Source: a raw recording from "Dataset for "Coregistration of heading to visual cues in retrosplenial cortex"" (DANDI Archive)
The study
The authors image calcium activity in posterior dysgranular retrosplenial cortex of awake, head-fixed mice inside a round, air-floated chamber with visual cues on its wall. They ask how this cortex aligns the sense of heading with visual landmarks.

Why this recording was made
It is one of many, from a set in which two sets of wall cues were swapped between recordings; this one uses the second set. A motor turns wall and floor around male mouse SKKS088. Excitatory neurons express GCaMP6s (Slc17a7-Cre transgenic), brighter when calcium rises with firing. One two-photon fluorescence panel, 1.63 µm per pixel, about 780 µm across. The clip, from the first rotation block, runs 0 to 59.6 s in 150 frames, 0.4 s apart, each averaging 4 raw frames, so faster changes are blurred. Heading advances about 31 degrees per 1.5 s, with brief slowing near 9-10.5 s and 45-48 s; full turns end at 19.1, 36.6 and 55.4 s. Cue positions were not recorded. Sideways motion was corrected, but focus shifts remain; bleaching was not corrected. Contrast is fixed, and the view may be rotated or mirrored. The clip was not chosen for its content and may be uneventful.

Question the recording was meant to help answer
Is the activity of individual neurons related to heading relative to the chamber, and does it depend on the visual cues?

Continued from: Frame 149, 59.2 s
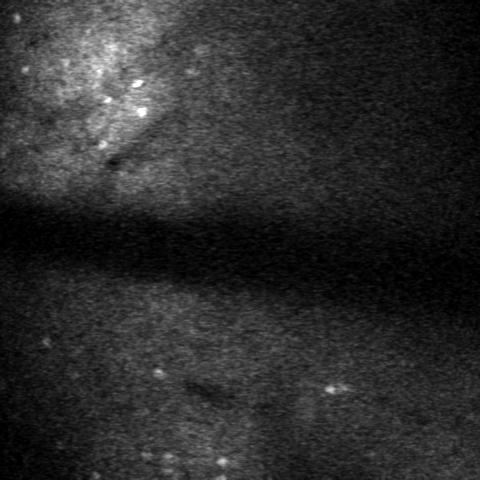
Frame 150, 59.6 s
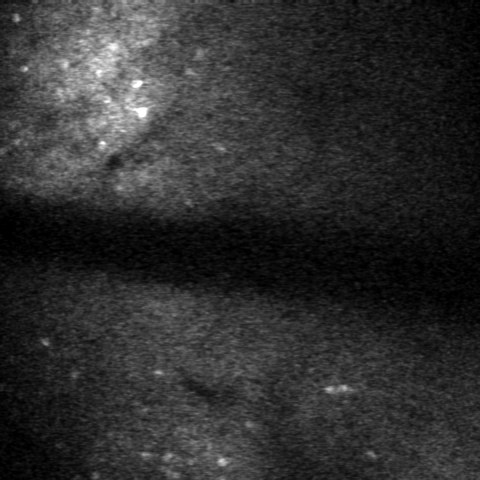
Little new firing is added in this last step, when the chamber turns only about 8 degrees in 0.4 s. A few faint cells emerge on both sides of the vessel shadow, including the loosely recurring one above it, and the brightest corner soma shows a short process-like extension. One corner soma loses about a third of its signal and the neuron near the lower dark gap about a fifth, both within the range of GCaMP6s decay. In the distant group, the bright member dims as its neighbour strengthens, possibly a handoff. A small depth shift could contribute, but the vessel gaps keep their shape and nothing here requires one.

Over the clip, sparse firing passed among intermixed neurons. A few cells, chiefly two at the lower edge, lit up at nearly the same heading on successive turns. A larger set fired together near 23, 33, 42 and 52 s, at two roughly opposite headings, so it is not a single-angle code. Heading tuning is therefore supported for some cells, not for the population as a whole. With cue positions unknown, this clip cannot test whether the cues drive it.

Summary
Sparse firing passes among intermixed excitatory neurons of retrosplenial cortex as the chamber turns around a fixed head. In other work, this region combines visual input with head-direction signals. Here GCaMP6s rises within about a second in single somata, holds for seconds, then decays over roughly 1-2 s, so calcium trails firing. No wave crosses the tissue, and adjacent cells often fire at different times.

Two patterns overlay this turnover. Some cells recur at similar angles: at the lower edge, one neuron bursts at 13.2 and 49.2 s and its neighbour follows from 14.4, 31.6 and 51.2 s. A larger set lights up together near 23, 33, 42 and 52 s, with up to about fifteen cells rising in 0.4 s and few falling. Other predictions fail: the lower-left pair of 7.6 s does not return near 27 or 44 s.

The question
The movie answers the heading part partly, and the cue part not at all. Of the 120 brightest cells, about a fifth repeat their angular profile over the three turns better than chance shifts allow, against 2-8% when a wrong turn length is assumed. The best single cases are the lower-edge neighbour, with onsets within 15 degrees on three turns, and its predecessor, within 10 degrees on two of three. The corner cell of 12.4 s returns at 30.8 s and modestly at 48.4 s, but also at 54.4 s. The neuron just beyond the shadow, bright at 33 and 52 s, fired as strongly near 23 and 42 s, at roughly opposite headings, so it is not tuned to one angle. Three turns and unmeasured stepping leave tuning likely for some cells but not established. Cue positions are unknown, and this clip contains no cue swap.

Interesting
1. The joint events come about half a turn apart (headings near 40, 260, 80 and 260 degrees). They could be arousal or stepping bursts, or firing at two opposing headings, as known for some cells of rat dysgranular retrosplenial cortex [PMC6055052]. The vessel gaps keep their shape and abrupt gains far outnumber abrupt losses, so shared firing is likelier than a depth shift, which is not excluded. In another clip of the same mouse and field with the other cue set, no more than four cells rose so abruptly at once. More turns, a calcium-insensitive red marker and recorded stepping would decide.

2. Neighbours hand activity over: two corner cells at 36 s and back at 41.6 s, and the lower-edge pair in turns one and three. Local inhibition or merely different inputs could explain this; the pattern is secure, the mechanism a guess. Cross-correlations over many turns, then interneuron silencing, could test it.

3. In the distant group at least three adjacent cells are active at different times, one only after 52 s. Stepping, arousal or slow drift in depth might drive the replacement. Confidence is low to moderate; turns in both directions, with pupil recorded, would help.

